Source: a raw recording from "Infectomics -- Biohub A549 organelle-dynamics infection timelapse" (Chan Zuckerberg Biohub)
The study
Live A549 human lung adenocarcinoma cells with fluorescent reporters are imaged in 3D over time on Mantis, a combined label-free and light-sheet microscope. With this marker, 45 fields were filmed with dengue virus at MOI 5 and 9 uninfected control fields.

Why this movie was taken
It is one dengue field of a collection on organelle dynamics during infection; nobody chose it for what it shows. Left panel: light-sheet fluorescence, green = TOMM20 (mitochondria), magenta = pAL40 (viral infection reporter). From general knowledge, not the record, sensors of this kind are anchored in the endoplasmic reticulum and move into the nucleus once the viral protease cuts them. Right panel: label-free phase of the same field, one plane. 67 frames, 30 min apart, from 4 h to 37 h after infection (taking the archive's 'hours post perturbation' as the first frame); 0.227 µm per pixel. The fluorescence is a projection that may not span the cells' whole depth, shown with fixed contrast and gamma 0.7; the brightest parts can saturate. Bleaching, drift and focus are not corrected. Fields of one well can overlap.

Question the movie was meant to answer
Over this period, what happens, if anything, to the reporter signal, the mitochondria and the shape and number of the cells, and does it differ between cells?

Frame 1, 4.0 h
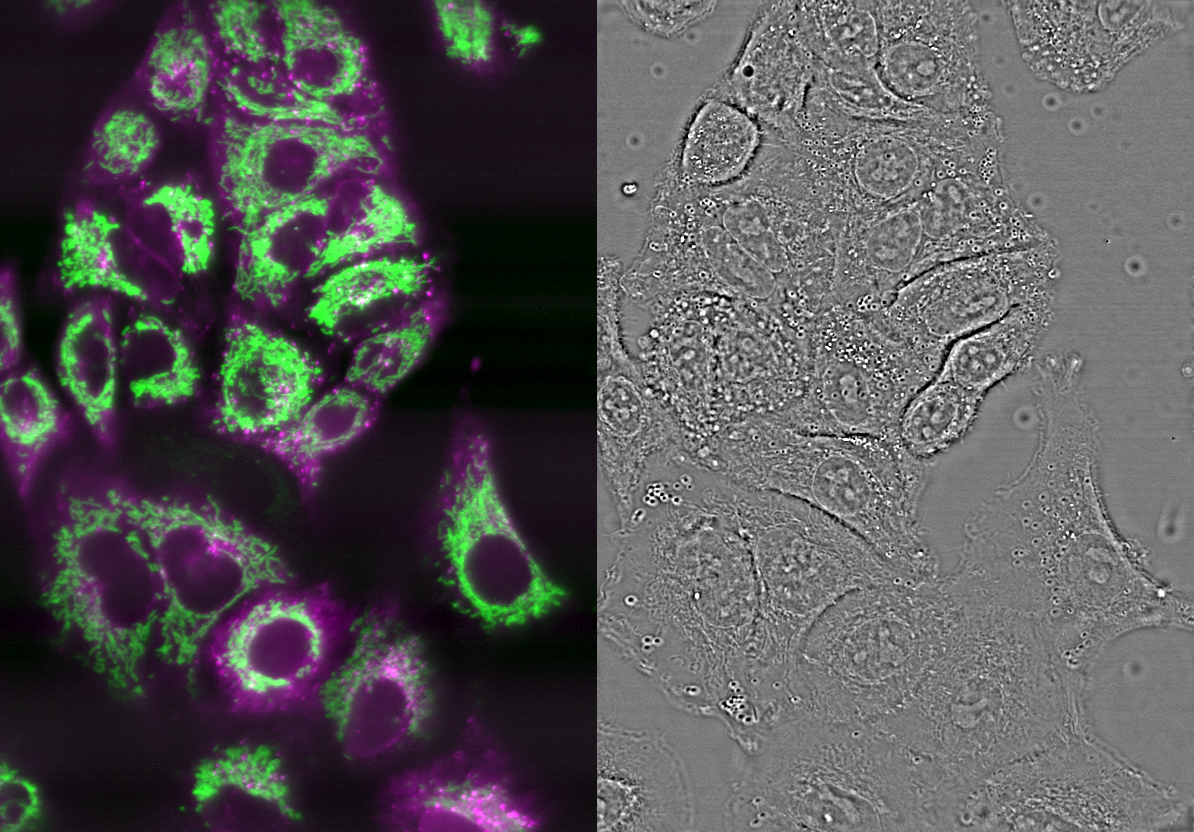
These A549 lung epithelial cells have been exposed to dengue virus, an RNA virus that other work shows enters by endocytosis, translates its genome at the endoplasmic reticulum (ER) and builds replication compartments from ER membrane. If pAL40 is the usual kind of sensor, the viral protease NS2B-NS3 would cut it off the ER and release it into the nucleus, so nuclear gain would mark a cell actively making viral proteins. TOMM20, in the mitochondrial outer membrane, reports the network that supplies ATP and anchors antiviral MAVS signalling. Dengue has been reported elsewhere both to elongate and to fragment mitochondria, so either outcome is open.

At 4 h the cells look largely intact. Phase shows a cohesive island beside broad, flat cells, with smooth nuclei and distinct nucleoli; one compact, partly rounded cell sits at the island's edge. Mitochondria form threads and dense perinuclear baskets, tubular in the spread cells. The reporter lies mostly in the cytoplasm, with juxtanuclear clusters and puncta; the faint nuclear haze is probably out-of-focus light or basal leakage. No cell shows clear nuclear accumulation, as expected before much protease exists. Both markers vary greatly between cells, one nearly lacking TOMM20, so each cell must be judged against its own starting level.

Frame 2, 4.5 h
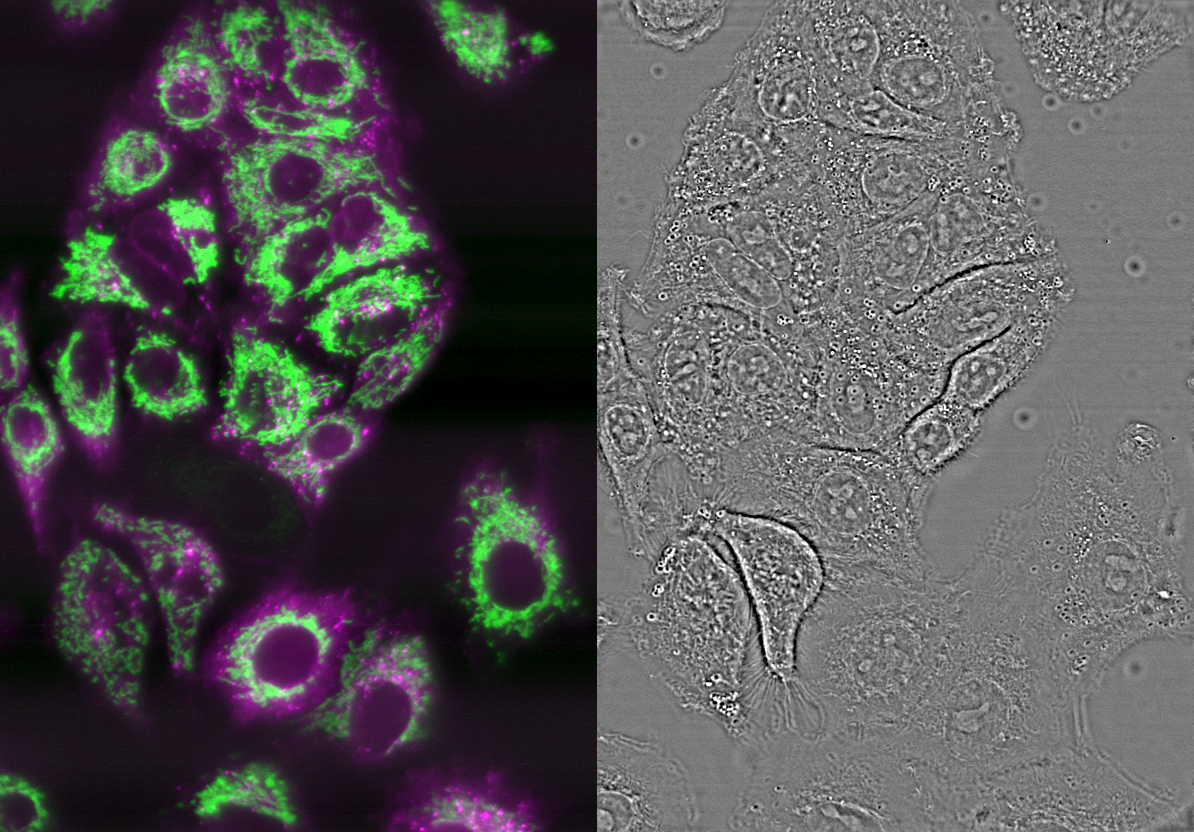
Two cells are probably entering mitosis this half hour, with no sign yet of viral protease activity. The two broad cells below the island have pulled in their margins. One is now a thick wedge with a strong phase edge, trailing retraction fibres where it was still attached. In both, the long mitochondrial threads of 4.0 h have become short, scattered pieces that lie over the area where the nucleus was clear. Neighbours contracting together, with fibres left behind and mitochondria divided, fit mitotic rounding better than loss of adhesion or stress from handling, although no chromosomes can be made out yet. Nothing ties it to infection. The tapered cell that stands free to the right of the island has withdrawn its long process, and its mitochondria now surround the nucleus more evenly.

The compact cell at the island's edge has flattened again and shows a distinct nucleus, so its rounding was reversible rather than an early sign of death.

Elsewhere TOMM20 still marks threads and dense perinuclear networks, rearranged with cell shape. Reporter puncta shift, but no nucleus clearly gains signal.

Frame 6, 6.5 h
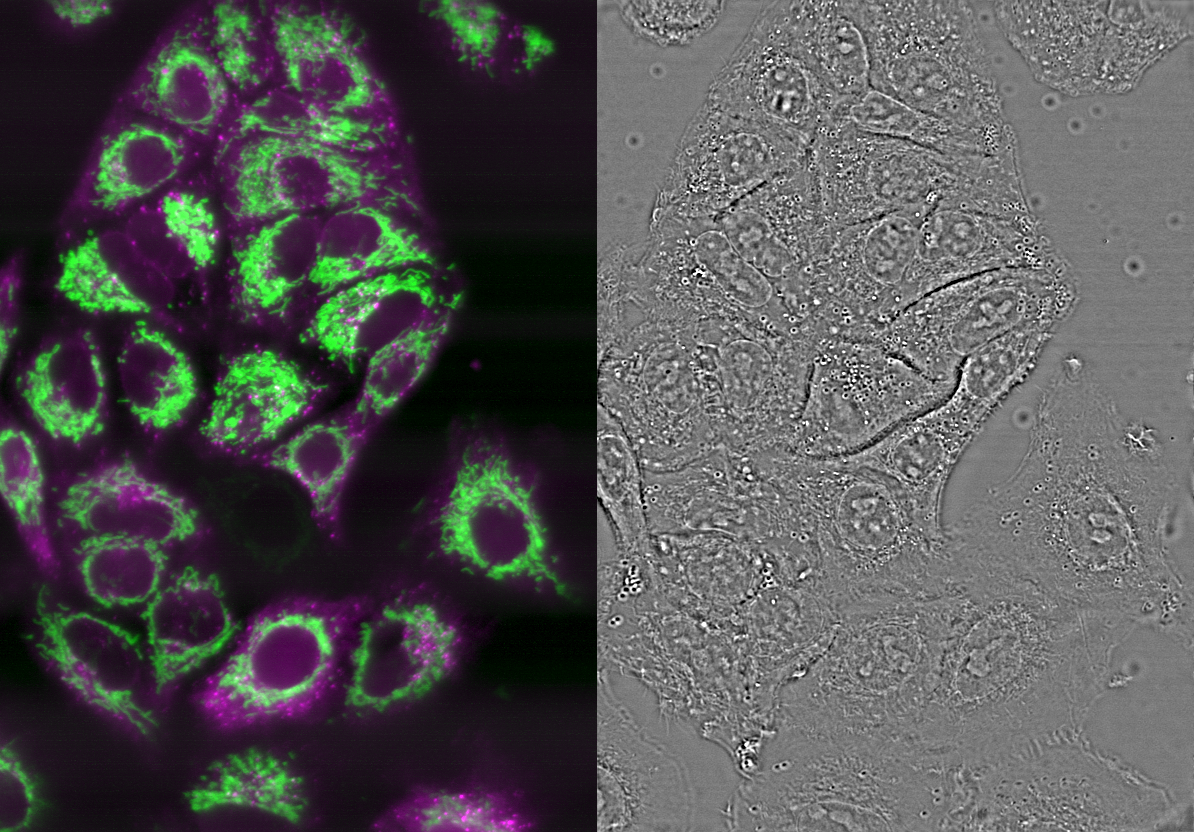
The two cells that had pulled in have divided. By 5.0 h both were compact and held by retraction fibres, one with a band-like structure across it that is probably its chromosomes. By 5.5 h four smaller cells occupied their place, and by 6.5 h these have flattened, with distinct nuclei. Near-synchronous division suggests the mothers were themselves sisters, and shows that exposure to virus has not blocked the cycle in these cells, though whether they are infected is unknown.

Their mitochondria changed with the cycle. Short, scattered pieces in the mothers became longer threads wrapped around each daughter nucleus, consistent with the Drp1-driven mitotic fission and later refusion known elsewhere, rather than a viral effect.

Reporter gathers beside the nucleus in some daughters, probably as ER and Golgi reassemble. No nucleus clearly gains signal, even where chromosomes have just been repackaged. One central island cell now has thickened margins, its fate still open.

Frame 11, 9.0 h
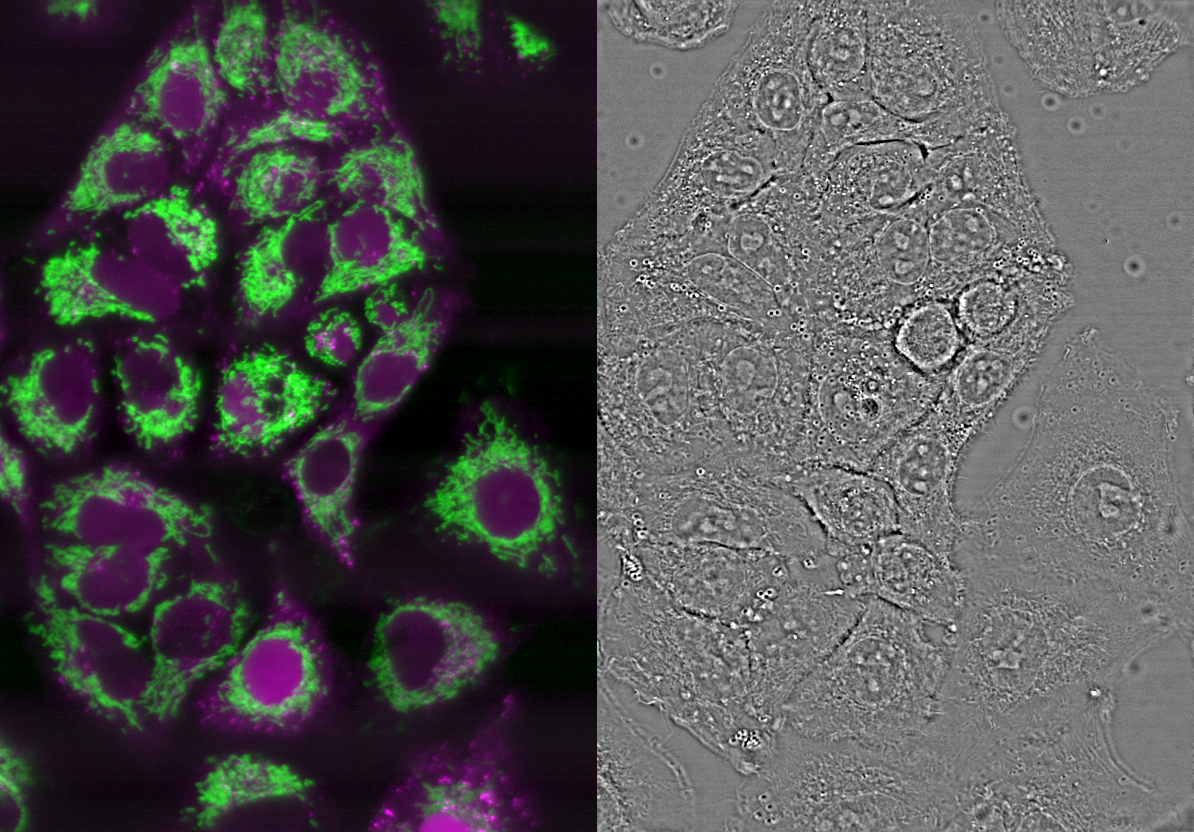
Viral protease has probably become active, first in a few cells. In the spread cell just below the island, nuclear reporter roughly doubles from 7.5 h to 9.0 h while the surrounding cytoplasm dims by a third, so the nucleus goes from slightly dimmer than the cytoplasm to more than twice as bright. This fits cleavage from the ER and nuclear import better than simply more reporter being made. The thick-margined central island cell responds as early: it flattens, and by 9.0 h its nucleus is over three times brighter than its cytoplasm, beside gaps in its mitochondria that are probably vacuoles. Neither divided in this interval, so mitotic envelope breakdown does not explain the filling. A third cell, cut by the field's lower edge, also has a bright nucleus. Many other nuclei fill only slightly, which could be early cleavage or uncut leakage. Mitochondria in the first responder still ring the nucleus as threads, so protease activity precedes any obvious collapse. An 8 h onset matches a similar sensor in dengue-infected U2OS cells (PMC9640912).

Division continues: an upper island cell splits by 7.5 h, and the right-edge cell and the TOMM20-poor cell round at 8.5 h and become pairs by 9.0 h. The right-edge cell's mitochondria scattered as short pieces, then passed to both daughters.

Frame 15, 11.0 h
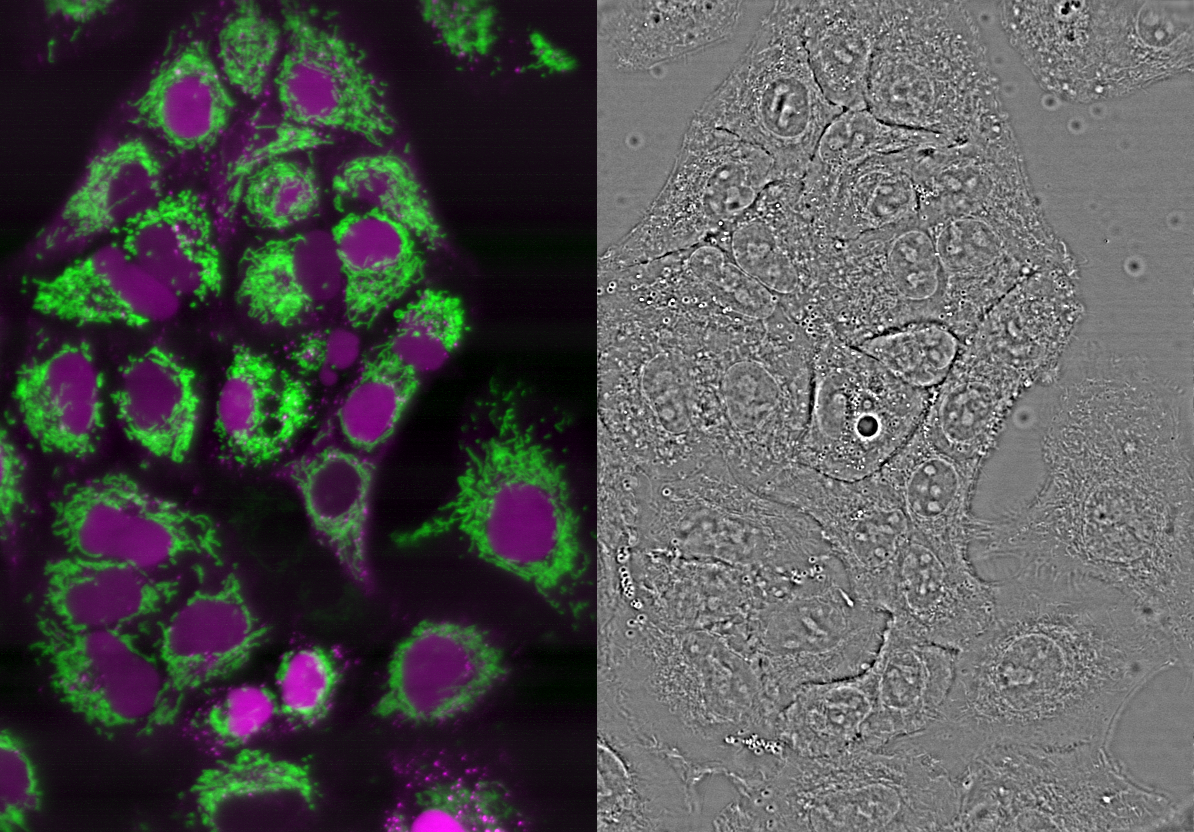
Even the strongest early responder can still divide. By 9.5 h its reporter has left the nucleus and spread through the cytoplasm as the cell contracts. By 10.0 h it is two round daughters, and by 10.5 h both nuclei are bright again. Loss at nuclear envelope breakdown and rapid re-import fit a soluble reporter already cut free, so the brief nuclear loss is mitosis, not falling protease activity.

Nuclear reporter now also rises in many other cells, at different rates. In the lower-right spread cell, the juxtanuclear reporter fades as the nucleus fills, from dimmer than its cytoplasm at 8.5 h to about twice as bright at 11.0 h without division. Uninfected fields of this experiment keep nuclei darker than the cytoplasm, so spreading cleavage explains this better than leakage. A small spindle-shaped cell at the island's lower tip keeps a dim nucleus, and the TOMM20-poor daughters have too little reporter to judge.

Mitochondria remain mostly threadlike in cells with filling nuclei. In one central cell they are displaced around probable vacuoles. One right-edge daughter has a small reporter-filled body beside its nucleus, possibly a micronucleus from its recent division.

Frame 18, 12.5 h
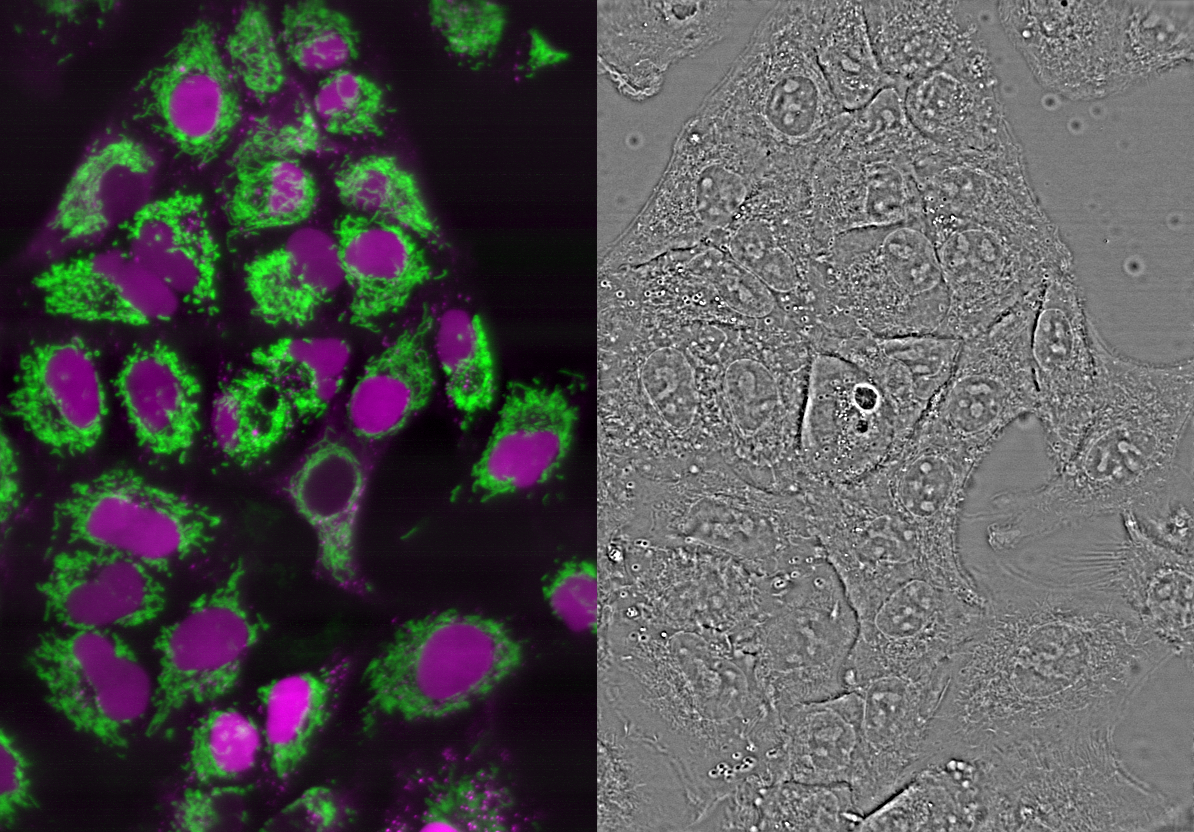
Cells with reporter-filled nuclei keep completing mitosis, so any protease activity at this stage does not stop the cycle. The spread cell right of the island was flat at 11.0 h, but by 11.5 h it is a furrowed, two-lobed cell, its reporter dispersed and its mitochondria in short pieces. By 12.0 h its daughters are spreading apart with refilled nuclei, and their mitochondria lengthen again. An upper island cell rounds at 11.5 h, and its two daughters' nuclei brighten through 12.5 h. A bottom-edge cell probably divides too. This repeated loss and rapid return shows a soluble, importable pool, but refilling alone cannot tell fresh cleavage from reporter already free.

The lower-right spread cell is more telling: its nucleus brightens without division, supporting continued cleavage and import. The spindle-shaped cell still excludes reporter from its nucleus, so it probably has little protease. Daughters of the strongest early responder remain brightest. Nondividing cells keep threadlike mitochondria, and no cell is visibly dying.

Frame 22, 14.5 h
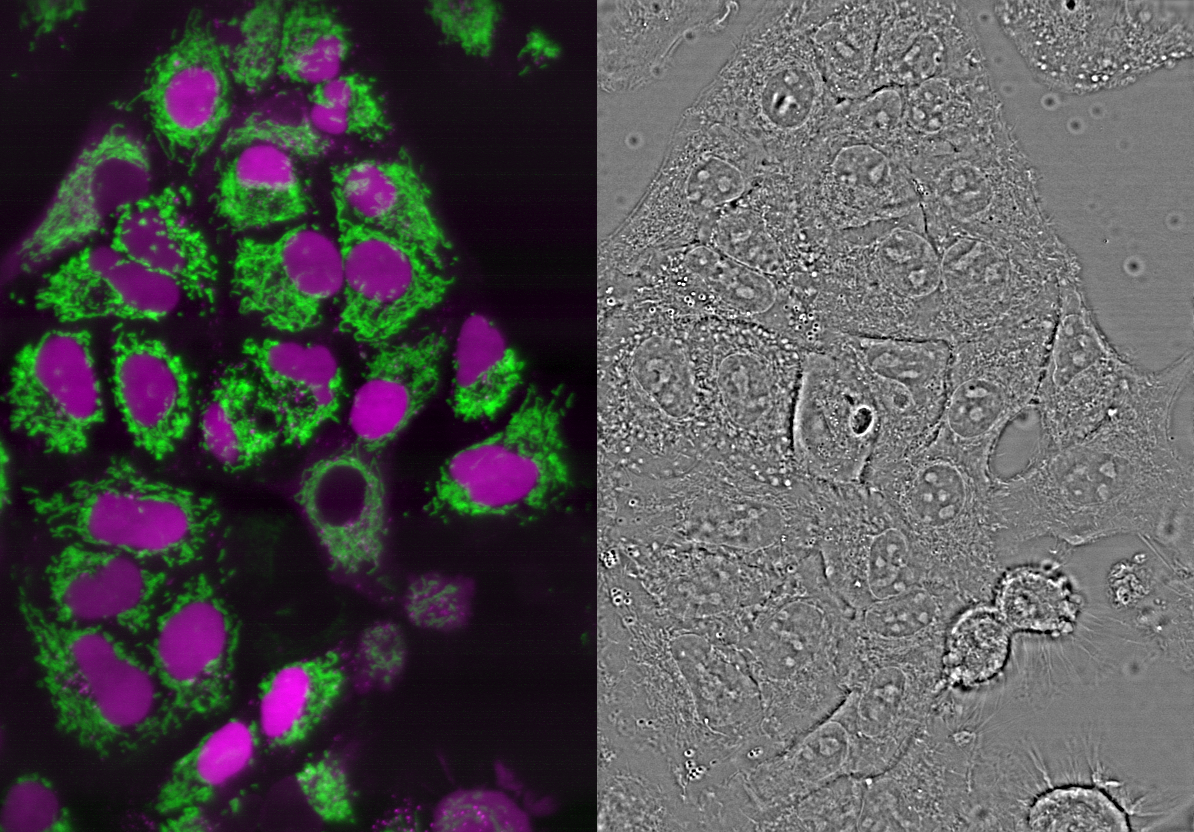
The lower-right spread cell, whose nucleus had filled with reporter without division, now divides too. At 13.5 h its nucleus is still bright. By 14.0 h the reporter has spread through the cytoplasm and the margins are retracting, and by 14.5 h phase shows two rounded lobes joined at a narrow waist. The sequence fits nuclear envelope breakdown releasing soluble reporter, then chromosome separation and cytokinesis within about an hour. TOMM20 shows mitochondria in both lobes, but their small, dim signal may mean the projection misses part of these tall cells, so it is not evidence of mitochondrial loss.

The bottom-edge early responder also rounds on retraction fibres at 14.5 h, its reporter now diffuse, probably entering mitosis.

The spindle-shaped cell still excludes reporter from its nucleus, and the early responder's daughters remain brightest. Most nondividing cells keep threadlike mitochondria. One left-island cell is an exception: its mitochondria are already short and beaded at 12.5 h, and by 14.5 h several pieces lie over its reporter-filled nucleus. It does not round up, so this is not mitotic fission, but one cell is too little to attribute to virus. No cell is clearly dying.

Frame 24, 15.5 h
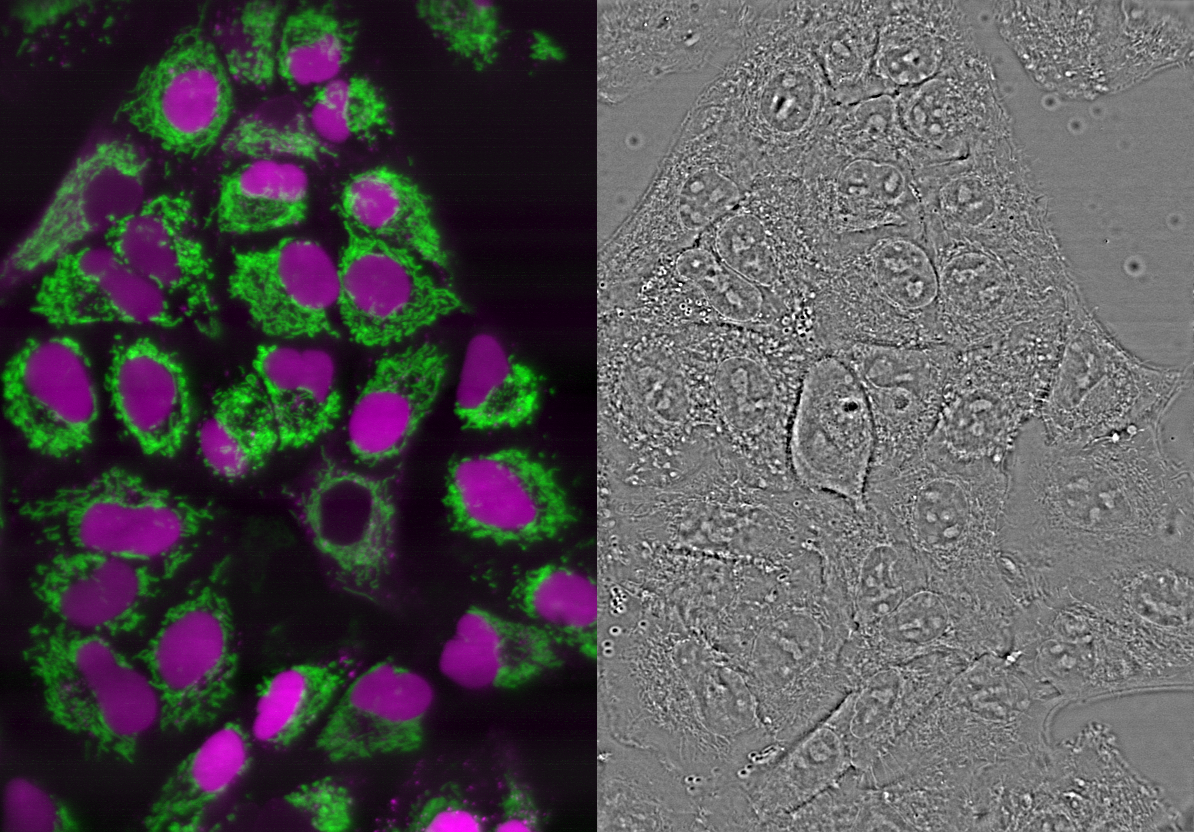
The lower-right cell has finished dividing, and its daughters rebuild their nuclei quickly: by 15.0 h both have flattened and refilled with reporter, and TOMM20 shows ample mitochondrial networks beside the nuclei. The sparse signal at 14.5 h therefore reflected tall, rounded cells incompletely captured, not mitochondrial loss. One daughter's nucleus becomes notched by 15.5 h, facing the mitochondria-rich side, perhaps shaped by the centrosome and Golgi region. The bottom-edge early responder also divides, leaving two very bright nuclei by 15.0 h, so high reporter still does not predict mitotic arrest.

The left-island cell's mitochondria partly clear from over its nucleus and gather around it, but they stay short and beaded, so only their position has recovered. In the vacuolated central cell the large inclusion shrinks and mitochondria close over the gap, while its margins thicken and draw in. Its nucleus retains reporter, so contraction has not reached envelope breakdown, and its cause is open.

The spindle-shaped cell still excludes reporter. So, nearly, does a wedge-shaped cell at the island's upper left, whose nucleus only equals its cytoplasm. No cell is clearly dying.

